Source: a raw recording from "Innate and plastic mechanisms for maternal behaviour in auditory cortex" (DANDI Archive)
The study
Virgin female mice can learn to retrieve isolated pups while co-housed with a mother and litter. The authors imaged calcium in excitatory or inhibitory neurons of female auditory cortex while playing pure tones, recorded pup calls and tempo-morphed calls, to ask how much cortical sensitivity to pup calls is innate and how experience and oxytocin shape it.

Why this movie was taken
It is one of many recordings collected to measure sound responses across cell types and levels of pup experience; it was not chosen for what it shows and may be uneventful. It is in vivo two-photon imaging of left auditory cortex in a pup-experienced (co-housed) virgin female, recorded as C57BL/6. A calcium indicator (type not recorded) is in inhibitory neurons; a cell brightens as calcium rises with firing. Pure tones in half-octave steps were played, but sound times are not stored. One grey panel, 228 frames about 0.26 s apart, 0 to 58.11 s, excerpted from raw frames 1043-1276 of 1450. A centred 7-frame running mean (1.8 s) and 1.3 px smoothing blur fast changes; fine flickering grain is photon noise. Contrast is fixed; motion and bleaching are uncorrected. Enlarged 1.5-fold; scale not recorded; the picture may be rotated or mirrored.

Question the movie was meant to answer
Do inhibitory neurons in the auditory cortex of a pup-experienced virgin change in brightness while tones are played, and if so which cells, when and by how much?

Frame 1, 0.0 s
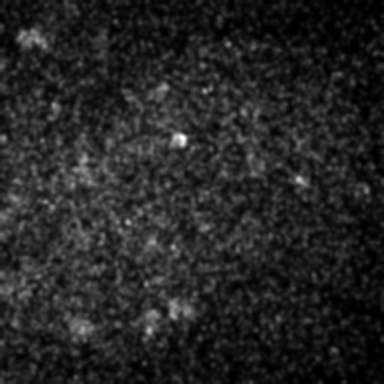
These are inhibitory interneurons of the auditory cortex, a sparse minority scattered among excitatory cells that carry no indicator here and stay dark. Interneurons release GABA; in auditory cortex generally, thalamic and local excitatory input drives many of them within tens of milliseconds of a tone, and their inhibition sharpens the timing and tuning of their excitatory neighbours. When an interneuron fires, calcium enters through voltage-gated channels and the indicator brightens, then fades over roughly a second as calcium is pumped out. The recording asks which of these cells tones engage in a female experienced with pups, whose cortical inhibition may have been reshaped by co-housing.

At the start, the population looks mostly quiet. One compact soma stands out, a smaller bright spot lies some distance from it, and a loose group of dimmer, soma-sized patches sits together elsewhere, with a further patch far from both. Between them a weak haze probably comes from labelled dendrites and axons, and in the close-up a faint thread ending in a loop may be one such process, though grain makes this uncertain. A single frame cannot separate high calcium from strong indicator expression, so the bright soma is not yet evidence of firing.

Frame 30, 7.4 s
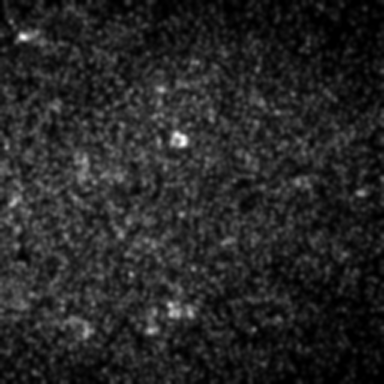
Most of these interneurons hold a fairly steady calcium level, and none shows the steep rise and decay of a strong tone-evoked burst. The brightest soma stays lit throughout, so either it fires tonically or it simply expresses more indicator. At 7.4 s it appears as a ring around a dim centre, as expected when the indicator fills the cytoplasm but is kept out of the nucleus, though such fine detail is close to the photon noise.

Three cells change modestly. The isolated cell far from the others brightens by about two-thirds between 3 and 4.9 s and stays up. One interneuron in the cluster rises by about half from 3.6 s and holds that level for some three seconds. The small cell on the other side of the bright soma climbs slightly until 5.4 s, then loses about half its signal by 7.4 s. The neuropil haze is level and the cells keep their positions, so these are more probably small calcium changes than tissue movement, although a slight axial shift cannot be excluded. The looped thread suggested earlier does not persist and was probably noise.

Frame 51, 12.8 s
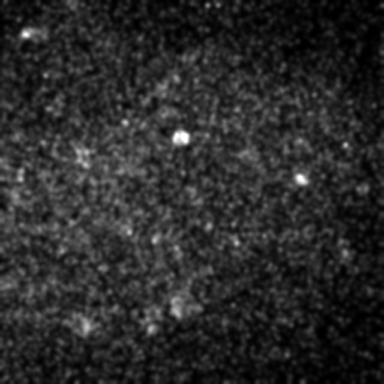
The small cell brightens late in this interval, as calcium entry during firing would produce. It stays faint to modest until 12.0 s, then becomes a compact bright spot by 12.8 s, so it had not simply fallen silent. The brightest soma loses about a third of its signal from 9 to 11 s and has recovered by 11.5 to 12.8 s. The neuropil haze also begins to brighten slightly at the end, so several labelled processes may be gaining calcium together.

The cluster interneuron goes the other way: after a second modest rise around 9 to 10 s it fades to about half by 12.5 s, as firing that slackens would predict.

Brain movement argues for some caution. From about 11 s the whole set is displaced together by roughly a sixth of a soma width, and the clustered somata lose their crisp outlines. A shift that small cannot create the small cell's rise, because the other cells do not brighten with it to the same degree, but it may exaggerate the dimming of the cluster cell. Without the small cell's decay or the tone times, a tone response cannot be claimed.

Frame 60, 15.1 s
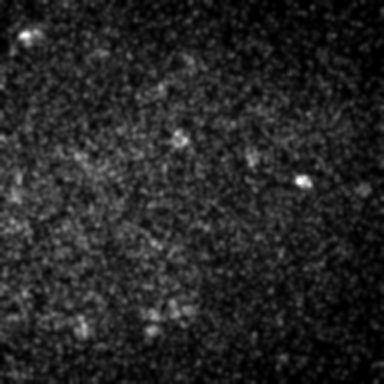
The small cell completes a calcium rise and starts to decline. Its signal has more than doubled since 12.0 s, peaks at about 14.1 s and has lost some 15 per cent by 15.1 s. A rise of two seconds followed by a slow fall is what a burst of firing and gradual calcium clearance would produce, with the true onset blurred by the averaging. The soma between it and the brightest cell, barely visible before, more than doubles by 14.8 s, lagging the small cell slightly, so the two may share input. The neuropil haze peaks near 13.1 s, about a tenth above its earlier level, and settles back.

The brightest soma moves the opposite way, losing about 40 per cent of its signal between 12.8 and 14.8 s, as a pause in firing would do, and the cluster interneuron stays low. These opposite courses argue against a change common to the whole image. The small sideways displacement of the tissue is still present at first and relaxes after 14 s. It could blur outlines but does not explain one cell doubling while its neighbour dims. No tone response can be assigned without sound times.

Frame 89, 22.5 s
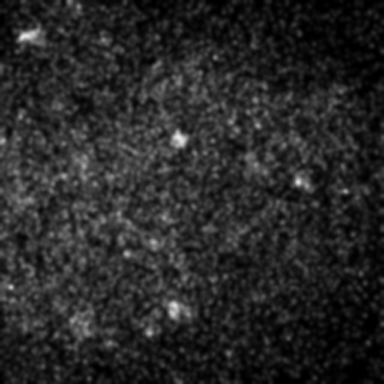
One interneuron in the cluster gives the clearest burst so far. It is nearly lost in the haze until 17.7 s, climbs steeply between 18.2 and 19.7 s, peaks near 20.5 s at about five times its earlier brightness above the surround, and has halved by 22.0 s while staying above its starting level. A fast rise and slower fall is what calcium entry and clearance would produce, although the running mean hides the true onset. A thin process above the soma appears with it, probably a dendrite filling with calcium. Its clustered neighbours do not brighten.

Other cells join at the same moment. The isolated far cell gains about 60 per cent between 18.2 and 19.7 s, and the small cell, which had been declining since 14 s, rises again to a smaller second peak at about 19.5 s before falling by 21.2 s. The haze is slightly raised near 19.2 s. The small cell therefore had two events rather than one long plateau. Cells so far apart rising together suggests shared drive, from a tone or from arousal. The field does not shift sideways here, and the in-between soma and other patches fade meanwhile, so a focus change is a weaker explanation. Without tone times this cannot be called a sound response.

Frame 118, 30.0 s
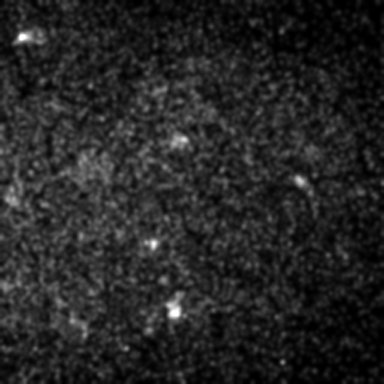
The same cluster interneuron brightens again, more strongly and for longer. It starts climbing just after 23.3 s, about five seconds after its first rise began, is brightest at 26 to 27.4 s at roughly twice its level of 23 s, and is declining but still bright at 30.0 s. That far outlasts the 1.8 s averaging, so if calcium is the cause the cell probably fired in a sustained or repeated way. The thin process above its soma reappears from 24.8 to 27 s, as it did in the first rise, fitting a dendrite that fills with calcium along with the soma. Its clustered neighbours mostly stay dim, apart from a brief flicker in one near 28 s.

Again it does not act alone. The isolated far cell rises by about 40 per cent to a peak near 25.5 s, the brightest soma peaks at 24.1 s, and the neuropil haze is about a tenth higher from 23 to 28 s. The small cell meanwhile declines until about 28 s. Two joint rises of the cluster cell and the far cell strengthen the case for input they share. From about 29 s a compact spot above the cluster emerges and is distinct by 29.7 s. Neither is demonstrably tone-driven.

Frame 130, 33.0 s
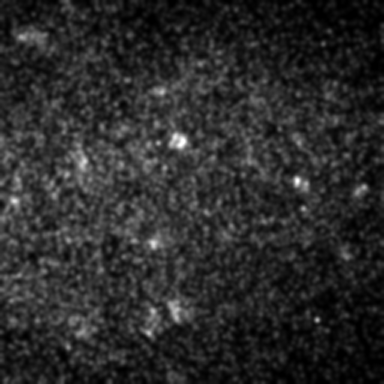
The cluster interneuron that rose twice now loses its signal. It falls by nearly half between 30.2 and 31.7 s and is a diffuse, dim patch by 33.0 s. Calcium being pumped out after firing stops would look like this, and the fall ends a rise that began near 24 s. The isolated far cell, which had risen with it, fades over the same seconds and is at half by 33.0 s, so the two also share their decline. The compact spot above the cluster holds until about 31 s and then weakens by roughly a third.

In the last second a different set turns upward. A clustered neighbour has doubled by 32.5 s, the brightest soma gains strongly from 31.7 s, a patch beyond the small cell emerges, and the neuropil haze starts to lift from about 32.8 s. The small cell strengthens only slightly. Fresh input reaching many labelled processes could do this. A small axial shift remains possible, but the cells keep their positions and one set is still falling as the other rises, which one movement through focus would not readily produce. No tone response can be assigned.

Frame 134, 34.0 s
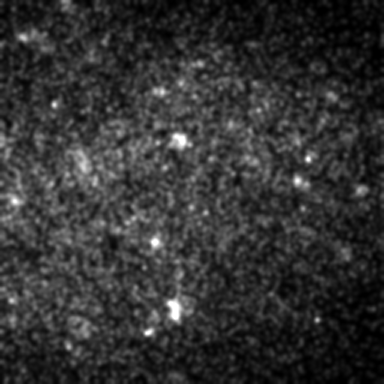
A shared brightening sweeps the labelled tissue. The neuropil haze, a mesh of interneuron dendrites and axons, has climbed by about a quarter since 32.3 s, while the darkest margins of the field stay level, so this is not extra light leaking in. Within the same second the cluster interneuron doubles from 33.0 to 33.8 s, its third rise, with its probable dendrite returning. The compact spot above the cluster, a patch at the tissue edge and a fine spot in distant neuropil strengthen too, and the brightest soma reaches a higher level. In sensory cortex elsewhere, neuropil responds more reliably than nearby somata and rises together over wide areas (PMC5519560). Common drive to many interneurons, from a tone or a change in arousal, is therefore the simplest reading.

The response is selective: the small cell, the far cell and two clustered neighbours stay level or decline slightly. A laser or focus change would be expected to touch these as well, which makes it less likely without excluding it. A sharp spot beside the small cell appears in one step at full strength and is probably single-frame noise. The running mean smears the onset, so the rise cannot be tied to a stored tone time.

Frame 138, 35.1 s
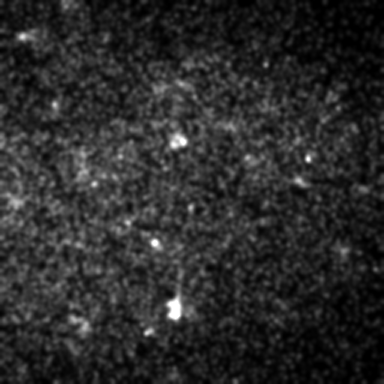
The shared brightening ends while the cluster interneuron carries on. The neuropil haze has lost more than half of its rise by 35.1 s, so the drive common to many labelled processes was short, little longer than the averaging window and probably briefer in reality. The elongated patch beside the brightest soma, the small cell and the tissue-edge patch dim with it, and the compact spot above the cluster slips slightly.

The cluster interneuron instead climbs to its brightest level yet at 35.1 s, so strong that much of its soma saturates the display. Its thin process, probably a dendrite, is joined to the soma. Calcium that keeps building after the common input has passed would be expected if this cell keeps firing, or if it clears calcium slowly after a strong burst. Its persistence as the rest falls also shows that it is not merely following the background. The brightest soma appears lobed, but at this noise level such detail does not show that the focal plane has moved. A distant fine spot vanishes after one averaging window and was probably a single-frame flash. A tone response still cannot be assigned.

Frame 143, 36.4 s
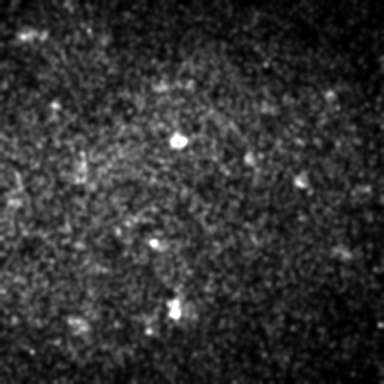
A second shared brightening follows the first by about two and a half seconds. The neuropil haze climbs again from 35.4 s and by 36.4 s is almost as high as before. The soma between the brightest cell and the small cell doubles over the same second, the small cell gains more than half, the brightest soma rises by a quarter, and the compact spot above the cluster recovers. Several interneurons and the surrounding mesh of processes rising in step is what common drive, from a tone or arousal, would produce. A return through focus is a weaker explanation, because the cells hold their positions and some clustered neighbours hardly change.

The cluster interneuron does not join this wave. It slips by about a tenth from its peak, and its probable dendrite, clear at 35.3 s, is fainter by 36.4 s, while the soma stays bright. That could be early calcium clearance in the thin process, whose high surface-to-volume ratio lets it empty faster, or simply a limited ability to show more on a nearly saturated display. The spot beside the small cell vanishes at 35.3 s after one averaging window, so it was a single-frame flash and not a structure.

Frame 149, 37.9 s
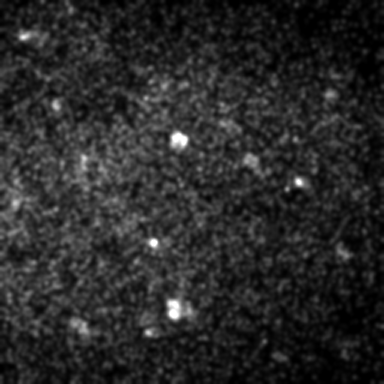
The second shared brightening crests and collapses. The neuropil haze holds until about 37.1 s and has fallen back most of the way by 37.9 s. The in-between soma peaks at 37.1 s at nearly three times its level of two seconds before, the compact spot above the cluster peaks at about 37 s, and the brightest soma reaches its highest signal so far at 37.6 s. A clustered neighbour beside the main cluster cell also rises briefly at 37 to 37.4 s. The somata fade a little later than the haze, as expected if calcium clears more slowly from cell bodies than from fine processes.

The cluster interneuron keeps its signal high more than four seconds into its third rise, and its probable dendrite strengthens again around 37.4 s. Sustained or repeated firing would do this, and the early clearance I suggested at 36.4 s now looks unlikely. The small cell dims slightly, and the row of fine spots near the compact spot disappears as the haze drops. The order, with haze and many cells falling together after rising together, fits a short common input better than movement through focus. Whether a tone supplied it cannot be assigned.

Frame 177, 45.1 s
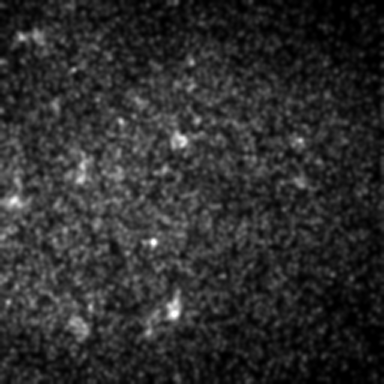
The cluster interneuron comes down from its third rise in two steps, as expected if firing slackens and calcium is pumped out with a small renewal on the way. Its soma drops by about 40 per cent to 39.4 s, regains a little from 40 to 41.5 s, sinks to less than half its peak by 43 s, and is climbing again at 45.1 s. Its probable dendrite shows during the middle renewal, at about 41 to 42.5 s.

The compact spot above the cluster follows a similar rhythm with larger swings: it halves by 38.9 s, is bright again at 40.4 s, nearly vanishes by 44.0 s and returns sharply at 45.1 s. The neuropil haze has a small crest at 40.2 s and begins a larger rise after 44.5 s. Both renewals of the cluster cell and the spot therefore fall with a lift in the haze, which supports input shared across the field.

Other cells differ. The small cell fades by about 40.5 s and stays dim, the in-between soma is lost by 44 s, and the brightest soma weakens, recovers near 42 s and weakens again. At the tissue edge a patch brightens strongly toward 45.1 s. No single tone can be assigned to these changes.

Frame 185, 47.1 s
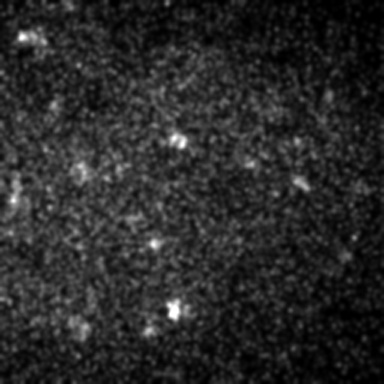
A third strong shared brightening passes through the tissue. The neuropil haze stands well above baseline from 45.1 to 46.3 s and has largely subsided by 47.1 s. With it the cluster interneuron makes a fourth main rise, climbing by about a third from 45.1 s to a peak near 46.6 s, as renewed firing and calcium entry would produce. The isolated far cell almost doubles by 46.6 s, the soma between the brightest cell and the small cell doubles, the small cell gains about half, and the compact spot above the cluster strengthens to 45.6 s and then holds. The somata stay up a little after the haze falls.

So many separate cells rising in the same second point to common drive, from a tone or arousal, each cell then following its own course. The probable dendrite of the cluster cell is not visible during this rise, though it was in earlier ones. The process may lie just out of the plane or may have received less calcium this time. The brightest soma and a dim cell beyond it change outline, but no more than photon noise allows, and the field does not shift sideways. Tissue drift is therefore not needed to explain the rise, although no tone can be assigned.

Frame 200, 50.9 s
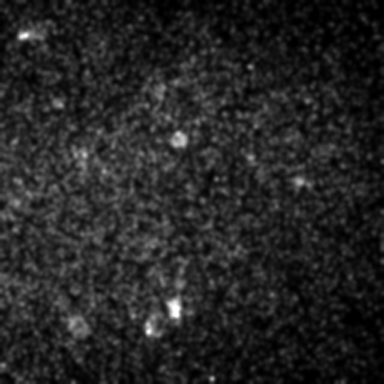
The cluster interneuron falls and then fires up again, so this interval holds two separate rises and not one plateau. Its soma loses about 40 per cent of its signal by 48.6 s and climbs from 49.2 s to nearly its former brightness at 50.2 to 50.9 s. The probable dendrite returns with this fifth rise, from about 49.7 s. Its steepest climbs near 40, 45 and 49.4 s, like the earlier pair near 19 and 24 s, come about four to five seconds apart, which would suit a regularly repeated stimulus, although the wait before the rise at 33.5 s was longer.

This rise is mostly its own. The neuropil haze shows only a slight crest near 49.8 s, the compact spot above the cluster fades from 48 s and is lost by about 50.7 s, and the tissue-edge patch declines steadily. One bright edge of the nearest clustered neighbour does strengthen by more than half between 48.6 and 50.7 s, so that cell may have been drawn in too. The brightest soma dims by about a quarter, and the small cell and the isolated far cell stay fairly level. The spot and the cluster cell therefore share some inputs but not all. Without tone times no response can be assigned.

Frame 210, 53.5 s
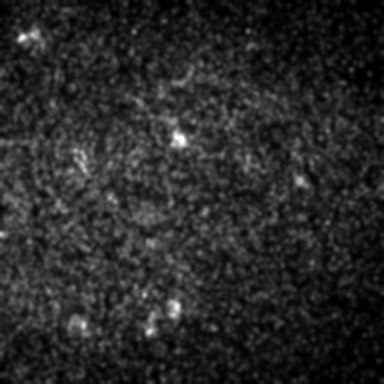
The cluster interneuron comes off its fifth rise, as expected if firing eases and calcium is pumped out. Its soma dims from 50.9 s, halves by about 52.5 s, stays low through 53.0 s and is recovering by 53.5 s. The high phase had lasted only some two seconds. The probable dendrite fades along with it.

The tissue as a whole is also quiet. The neuropil haze sinks to its lowest level of the recording at about 51.7 to 52.5 s, and the compact spot and the in-between soma stay near background, so little common drive is reaching these interneurons. One dim clustered soma halves and then recovers over the same seconds.

From about 52.7 s the trend reverses. The haze lifts, the brightest soma gains nearly half by 53.5 s, and the cluster interneuron turns upward half a second later. Renewed input reaching several cells could begin this way. The brightest soma fills out and thin threads appear in the haze nearby, which may be neurites gaining calcium, although at this noise level their outlines cannot be trusted. The small cell and the isolated far cell change little. No tone response can be assigned.

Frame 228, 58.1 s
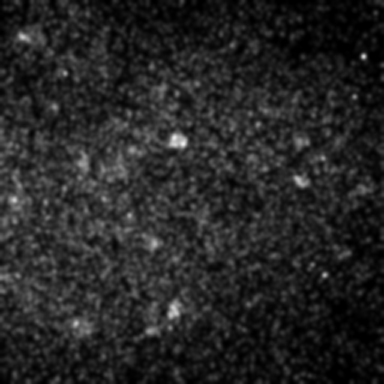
The recording ends with another shared brightening. The neuropil haze crests at about 54.5 s, and with it the cluster interneuron makes its sixth rise, up by half between 53.5 and 54.5 s. The compact spot above it more than doubles, and the soma between the brightest cell and the small cell more than triples to a peak at 55.0 s. The bright edge of a clustered neighbour gains about a fifth. The isolated far cell follows, rising by about 60 per cent to a peak near 56 s.

They fall separately. The in-between soma is up for only about two seconds, close to the averaging window, so its firing was probably brief. The cluster cell declines from 56 s and is about half its peak by 58.1 s, the spot holds until about 57.3 s, and the far cell loses half its signal in the last two seconds. Common drive from a tone or arousal, with each cell firing for its own time, explains this best. Another clustered soma and the small cell change little, and nothing shifts sideways, so movement is the weaker rival.

The cluster cell's repeated rises, mostly with a lift in the haze, make it the best response candidate, but without stored tone times none is demonstrably tone-evoked.

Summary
The labelled cells are GABA-releasing interneurons of auditory cortex. When one fires, calcium enters and its indicator brightens; the signal fades as calcium is cleared. One cluster interneuron was the most active. After two modest early rises it was lowest near 17 s, then rose six times, peaking at about 20.5, 27, 35, 46.6, 50.7 and 54.8 s, with a small renewal near 40 s. Its probable dendrite appeared in most of these rises. The small cell peaked at 14 s and again, less, at 19.5 s. The brightest soma never went dark but varied about threefold.

The neuropil haze also brightened in brief waves, strongest near 34, 37, 46 and 54.5 s, by up to a quarter, while the darkest margins stayed level. Several somata rose with them and others did not, which points to shared drive. Apart from a slight sideways displacement from about 11 to 14 s the tissue held still, and changes of soma outline were no larger than photon noise. Small axial movement cannot be excluded.

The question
Probably yes, in part. The cluster interneuron rises about fivefold above its surround at the first large event, from under 30 to about 147 raw units, and later swings between about 65 and 160. The upper values are minimum estimates because the soma saturates the display. The small cell and the compact spot roughly double or more, the in-between soma triples at 37 and 55 s, and the far cell gains 40 to 90 per cent.

Sound times are missing, but a clue survives. In six recordings from four mice of this dataset, the haze tends to brighten at the same point of a cycle of 20 raw frames, about 5.1 s. That agreement is unlikely by chance (about 1 in 1000), although I chose the period after seeing some of the traces. It suggests a sound repeated every 5.1 s. In this movie the steepest climbs of the cluster cell fall mostly within a second of that cycle (near 19, 24, 33.5, 40, 45, 49.4 and 54 s, with none near 29 s), so some are probably sound-evoked. In this movie alone the match is modest, the extra wave at 37 s does not fit, and which tone was played is unknown. One animal cannot show an effect of pup experience.

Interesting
1. The cluster cell climbs on most, but not all, turns of the apparent cycle. It may prefer some tone frequencies, or its response may depend on the animal's state. I am moderately confident that the rises are cellular and less sure that tones cause them. Aligning unsmoothed, motion-corrected traces to the stimulus log would decide, and staining for parvalbumin, somatostatin or VIP would identify the cell.

2. The haze waves are larger after 33 s and two come only 2.5 s apart, so sound alone may not explain them. Arousal or movement could add to them: in auditory cortex, heightened arousal slightly raises population activity while single cells go up or down (PMC10216262). Pupil and running records would separate these.

3. The compact spot often rises with the cluster cell and the haze (34, 40, 45 and 55 s) but is lost near 50.7 s while the cell is bright. It may be a small soma sharing some input, or a process with local calcium. Confidence is low; a z-stack would trace any connection.

4. The brightest soma stays lit throughout, perhaps from tonic firing, though strong indicator expression is equally likely. A calcium-insensitive second fluorophore or targeted recording would decide.

